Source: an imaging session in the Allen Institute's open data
# A mouse that brakes to answer, and the visual neurons that register the stop

This mouse was paid in water to lick whenever a picture changed, and it made each answer with its whole body. It ran, eased off around every flash, and braked hard if it meant to lick. Then it drank, often flicked its eyes sideways, and ran on.

Its visual cortex carried a record of that routine. In the anteromedial area, AM, a picture change set off two waves of activity 0.3 s apart. The first concerned the picture. The second came from a small group of cells that fired when the mouse stopped, even in front of a blank screen. One of them marked nine stops in ten. A few other cells that seemed to signal a reward or a missing picture were closely tied to eye movements or running. Because the mouse often braked by mistake, and sometimes ignored a real change, seeing and doing could be partly pulled apart.

## The circuit and the task

Primary visual cortex (V1) feeds a ring of higher visual areas. These include the lateromedial area (LM), the anterolateral area (AL) and AM, which lies at the border with parietal cortex. This Allen Institute session imaged excitatory neurons in all four at once, at two depths each between 145 and 289 µm, mostly in layer 2/3. There were 314 distinct cells: 98 in V1, 96 in LM, 78 in AL and 42 in AM. Each made the calcium indicator GCaMP6f, which brightens after spikes, and was sampled about 11 times a second. "Activity" below means the summed size of the calcium events inferred from that brightening.

The five-month-old male, head-fixed on a running wheel, was on its third session with a second set of eight natural pictures. For an hour, a picture flashed for 0.25 s every 0.75 s and repeated until another replaced it. A lick within 0.75 s of the change earned water. A few flashes were omitted. Five minutes of blank grey screen came before and after, and a film closed the session.

The basic visual responses were ordinary. Activity in V1 and LM peaked within 0.2 s of a flash. The median cell gave about one detected event a minute, and 52% of cells distinguished among the pictures. Together they identified the picture on 74% of held-out flashes, against 12.5% by chance. With 42 cells from each area, AM (36%) did about as well as LM (32%) and V1 (27%), and AL did worst (21%). A quarter of the cells responded reliably to the film, and picture-selective cells were no more likely to do so than others.

For 50 minutes the mouse ran at a median 25 cm/s and caught 72% of changes, after which it largely lost interest. A stop here means an abrupt halt, timed as speed fell through 10 cm/s. The mouse stopped on 156 of its 158 correct answers, a median 0.23 s after the change, well before the lick at 0.52 s. It also stopped on 40 of its 58 misses in those 50 minutes, usually licking too late. So over half of these misses were slow answers. It stopped falsely on 10% of the repeats it met while running, and was already going slower before those flashes appeared.

## 1. AM reports the change first and the stop second

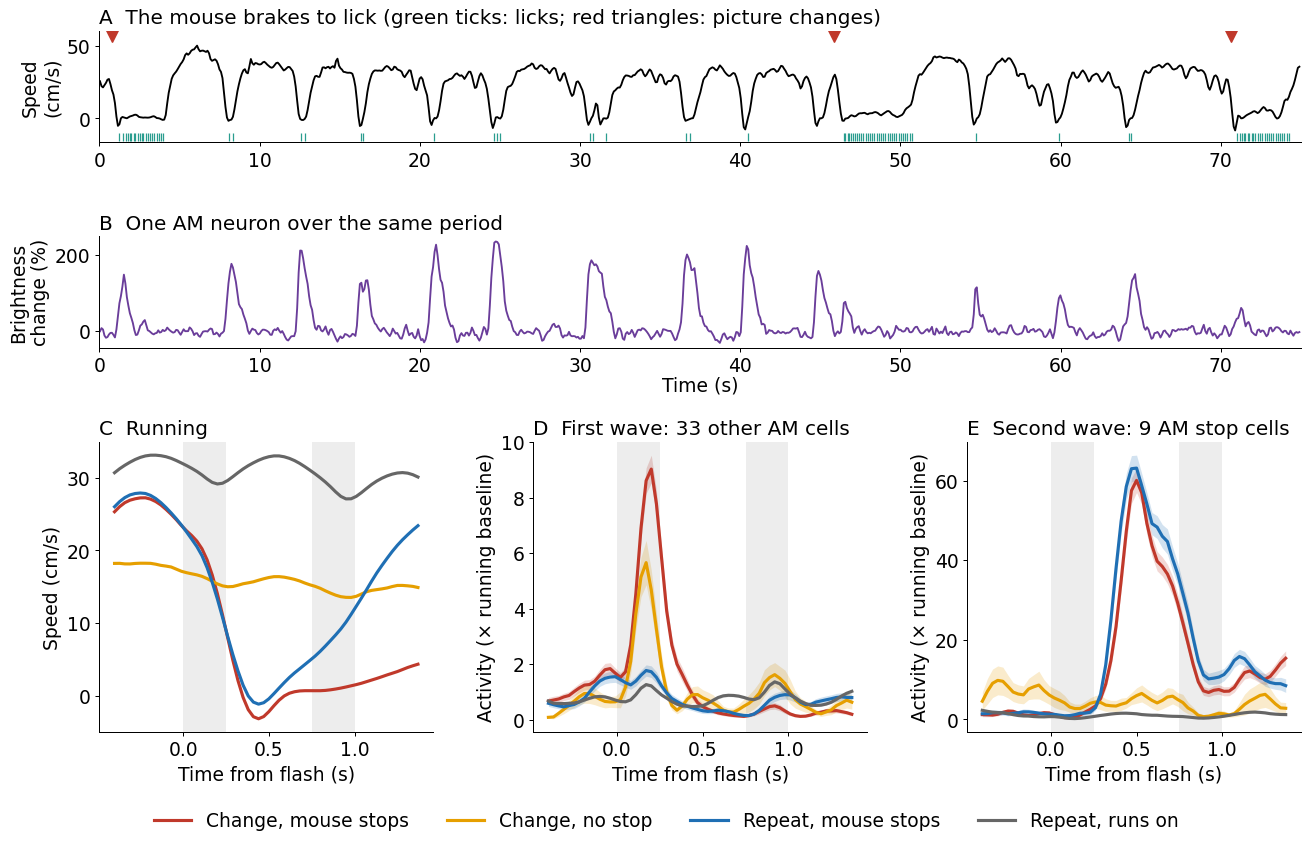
The upper traces show the routine and one AM neuron following it. In the averages below, grey bands mark flashes, and the baseline is a repeated picture that the mouse ran past.

AM favoured a changed picture most strongly. In the first 0.3 s, a picture drew 4.0 times as much AM activity when it had just changed as when it had been repeating. The ratio was 2.1 in LM and 1.4 in both V1 and AL. Eleven of 42 AM cells individually preferred changes, against 12 of 96 in LM and one of 98 in V1. One cell supplied about 60% of AM's extra activity, however. With all cells weighted equally, AM's lead was modest and uncertain, at 2.6 against 1.6 to 2.0.

This first wave peaked at 0.2 s and mainly followed the screen. Leaving aside the nine stop cells described next, AM activity averaged 6.0 times baseline over the wave for a change with a stop and 3.5 times for a change with no stop. A false stop on a repeated picture gave only 1.5 times. Most ignored changes came late in the hour, so the gap between the first two figures may reflect engagement.

The second wave peaked at 0.5 s and followed the body. The nine stop cells averaged 35 times baseline when the mouse stopped for a change and 43 times when it stopped for nothing. An ignored change left them at about 4 times, no higher than before the flash. One cell supplied 72% of this wave, but the other eight together still rose twelvefold.

The first wave probably reflects adaptation that accumulates along the visual pathway, leaving fresh pictures at an advantage. AM's strongest change cell fits this. It answered five of the eight pictures and ignored changes to the other three, so it was no general change detector. One omitted flash was enough to raise its next response nearly fourfold. Other work finds both visual and choice information in AM (Mesoscale functional architecture in medial posterior parietal cortex, eLife, PMC13537763). Here the picture and the movement were largely carried by different cells at different times.

## 2. The stop cells need no picture, lick or reward

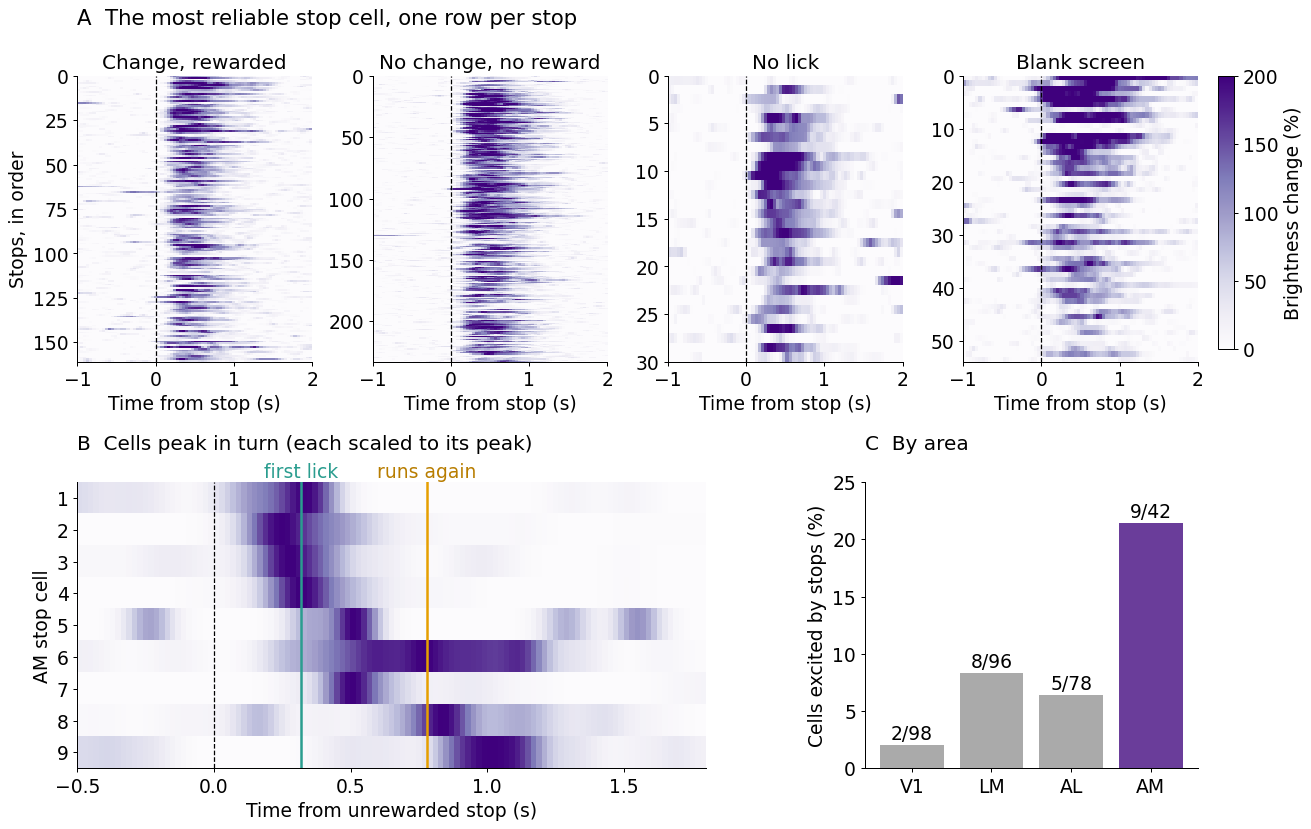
Stops on unchanged pictures excited 9 of 42 AM cells (21%), against 15 of 272 (6%) in the other areas. Total AM activity rose to 2.7 times its average in the second after a stop, while each other area fell by about a tenth. On held-out flashes, AM distinguished stopping from running on with a score of 0.99, where 0.5 is chance and 1 is perfect. Without its best cell AM scored 0.91. The other areas scored 0.65 to 0.70.

That best cell brightened by more than 50% after 398 of 442 stops in the first 50 minutes, and in only 1.5% of comparable stretches of running. It responded to 28 of the 30 stops with no lick in that period, and to 45 of 54 stops on the blank screen. Over the whole session, 92% of its large transients followed a stop within 1.2 s. The other eight cells were far less dependable, each firing on 2 to 65% of stops.

Braking shifts the brain slightly, most of all in the AM field, which could mimic such a signal. But this cell's raw fluorescence rose by 76% while the tissue around it rose by 5%, and its response was the same for small and large shifts. Nor was it following the eyes, since it responded equally on stops without a saccade, or rapid eye movement. It did have limits. Harder braking drew larger responses (rank correlation about 0.3). It marked only 19 of 41 stops without a lick in the task's last ten minutes and 5 of 21 during the film, when braking was half as hard.

On average, the nine cells fired in order. Four peaked 0.24 to 0.32 s after the stop and five between 0.5 and 1.0 s. The order held on separate sets of stops (rank correlation 0.92). Three of the later cells really marked the restart: their timing shifted with the moment the mouse set off again, and they stayed almost silent when it halted to drink. So the sequence probably tracks successive parts of the movement.

The best cell reached half its peak 0.18 s after the stop, too late to have commanded it. My guess is that these cells receive touch or limb-position feedback, or a copy of a postural command. The study cited above found some AM neurons that respond to touch, although it placed posture coding mainly in a neighbouring, more anterior area. Limb and face movements were not measured here.

## 3. V1 and LM fade while the mouse drinks

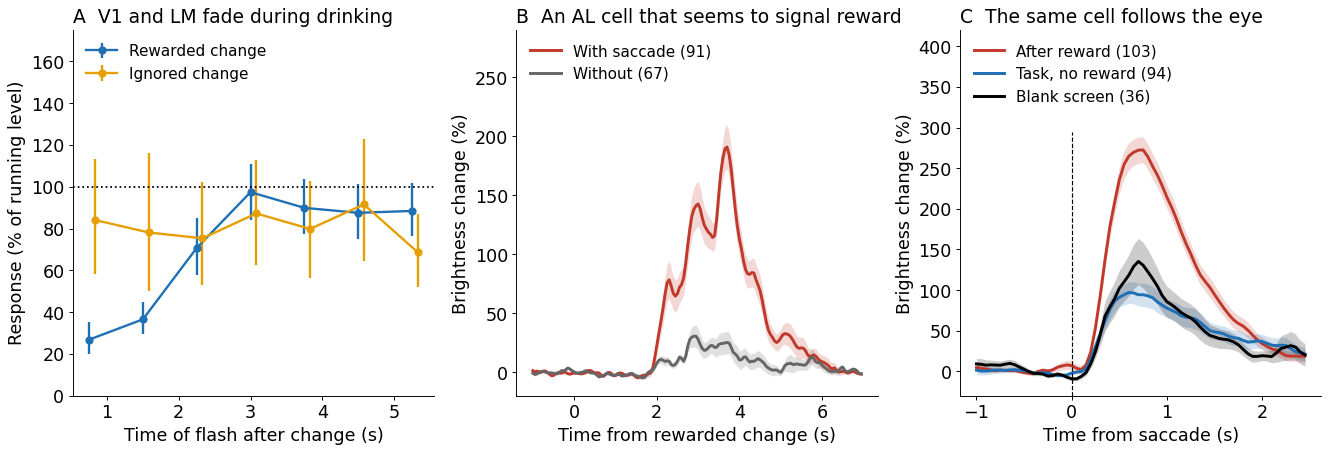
After a correct answer, the 104 picture-selective cells of V1 and LM lost most of their response (panel A). The next two flashes drew 32% of the activity that the same pictures drew during running (95% interval 27 to 38%). Responses recovered by 3 s, about when the mouse moved its eyes and set off.

Adaptation to the new picture explains little of this, because the same two flashes after an ignored change drew 81%. The pupil narrowed by only 2%, and the cells' raw brightness changed by about 1%, which argues against a loss of focus. A brief false stop left the next response at 89%.

Drinking itself may not be the cause. Standing still without licking reduced activity less, to roughly 70%, and mainly in V1. But such standing came late in the hour, usually with the gaze turned aside, and on the 31 flashes with the usual gaze, activity fell to 39%. The full population identified the picture on 79% of flashes during running, 43% during drinking and 46% during standing.

Running is known to amplify the visual responses of V1 pyramidal cells (Pakan and colleagues, 2016). The likeliest account is that a sustained halt withdraws this amplification, with drinking perhaps adding suppression. In this mouse, success was typically followed by about two seconds of poorer picture coding.

## 4. An apparent reward signal in AL follows an eye movement

Between 2 and 4 s after a rewarded change, AL activity rose to 2.2 times its task average. This looked like an area-wide response to reward, but one neuron supplied 88% of the excess.

That neuron followed the eye (panels B and C above). The mouse held its gaze almost still before a rewarded change, at 0.02 saccades per second, and made 0.36 per second towards the end of drinking. On 85 of the 91 rewarded trials with a saccade in one particular horizontal direction, the cell at least doubled in brightness. It did so on only 10 of the other 67. It also responded to 21 of 36 such saccades on the blank screen, but to at most a tenth of running starts that lacked one.

The eye does not explain everything. The cell's median peak brightening was about 380% for saccades after a reward and 84% for other saccades, and a large gap remained among saccades of similar size and landing point. Something about the drinking period amplified the response.

Across the four areas, 60 cells (19%) became more active after saccades. V1 is known to receive a direction-specific, non-visual saccade signal from the pulvinar nucleus of the thalamus (Miura and Scanziani, 2022). One AM stop cell also answered saccades, reaching half its peak in 0.12 s, and might receive a similar input. The AL cell took 0.34 s. That delay could instead mean that the new gaze brought something into its view, such as the edge of the monitor.

## 5. Three cells fill the gaps, but only during running

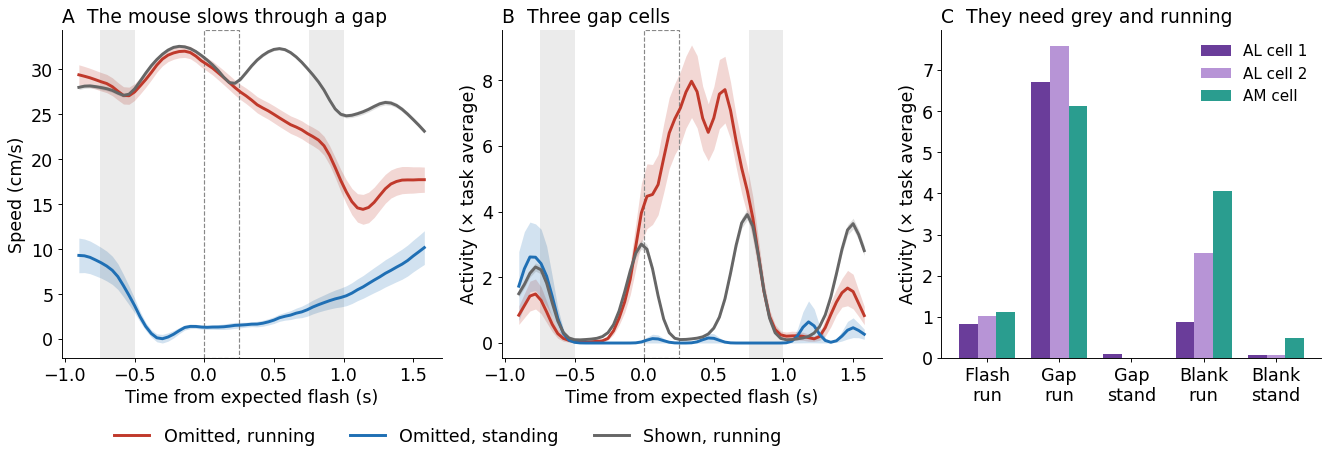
An omitted flash roughly halved activity in V1 and LM, while 14 cells across the four areas (4%) became more active. Three of the clearest, two in AL and one in AM, shared a pattern. Their average activity climbed late in the grey interval and was cut off by the next picture. If no picture came, they kept going, at five to eight times their activity during a shown flash.

They did this only while the mouse ran. Each fired on 27 to 54% of 117 omissions during running. Across 42 omissions during standing, just one cell fired, once. Most of those standing omissions fell near licking, but the blank screen confirmed the dependence: there the cells were at least eight times more active in running than in standing. This was not a rule for all omission cells, since at least two others favoured standing.

The mouse behaved in parallel (panel A). It slowed from 33 to 27 cm/s around each flash and sped up again if it let the picture pass. During an omission it kept slowing, and it then stopped for the returning, unchanged picture 49% of the time. Two of the three cells were at least twice as active before false stops. However, they predicted those stops no better than running speed already did.

The simplest mechanism is a running-related drive that each picture briefly inhibits, which requires no prediction of the missing flash. Against this as a full account, the cells were 1.5 to 7.6 times more active in omissions than during running on the long blank screen. Rebound from inhibition or real expectation could supply the extra. Inhibitory VIP neurons ramp in a similar way between familiar pictures, a pattern that is rare in excitatory cells (Garrett and colleagues, 2020). These three might lie downstream of that circuit.

## 6. On a blank screen, the movement group persists

Without pictures, V1 kept 56% of its task activity and LM 63%. AL kept 94%, and AM rose to 112%, with its gap cell and two stop cells supplying over half of AM's total. The contrast between V1 and AM held when only running periods were compared. This was an active state: before the task began, the mouse was already running, braking and licking at the empty screen.

Cells mostly fluctuated independently. Once each picture's average effect was set aside, pairs correlated at only 0.005 within an area and 0.003 between areas. Cells that preferred the same picture correlated somewhat more during the task, at 0.012 against 0.003, but only because they varied together while that picture was being shown. The advantage vanished during other pictures and was undetectable on the blank screen (0.004 against 0.003).

The AM stop cells stayed together. Their average correlation was 0.07 in the task and 0.07 on the blank screen, and six of the nine were already responding to stops before the first picture appeared. Measured movements and pupil size accounted for over half of their correlation. Across all pairs, the pattern of correlations on the blank screen resembled that in the task only weakly (0.10), and less once behaviour was allowed for (0.04).

Much of what spontaneous and task activity had in common therefore seems to come from the animal doing the same things in both. Shared input about movement could bind the stop cells without strong connections among them. Ten minutes of sparse activity could easily hide weak picture-related groups, however.

## 7. Large events reach the presumed dendrites of three AM cells best

Three small profiles in the upper AM plane each shared activity with a larger cell body 144 µm deeper. All three were displaced from their partners in the same diagonal direction, as expected of parallel apical dendrites crossing a tilted imaging plane. Two belonged to stop cells and one to the AM gap cell. Each pair is counted as one neuron throughout.

The coupling was lopsided. Between 90 and 100% of the large upper transients coincided with activity in the cell body, against 3 to 17% by chance. Yet only 28 to 57% of cell-body transients showed above, counting a 30% brightening at both depths. Size mattered, although even small events left a faint trace. For each unit of brightening in the cell body, the largest tenth of events produced 1.5 to 3 times as much above as the smallest third.

A similar asymmetry is known in layer 5 neurons of V1, where high-frequency bursts probably invade the apical dendrite and slower firing fades on the way (Francioni and colleagues, 2019). The same may hold for these more superficial cells. Their anatomy was not traced, though, and the indicator's own nonlinearity could exaggerate the effect of size.

## What this session can support

These results come from one mouse on one day, with one small patch per area and only cells active enough to be detected. AM's part rests on 42 neurons, several of them unusually strong. Nothing was manipulated, so the mechanisms remain proposals, and one session cannot say whether training created the stop cells.

Within those limits, all four areas carried the picture, and V1 and LM responded best while the mouse ran. AM stood out for what it added. It emphasised that the picture had changed and then, through a mostly separate set of cells, followed the movement with which the mouse answered.

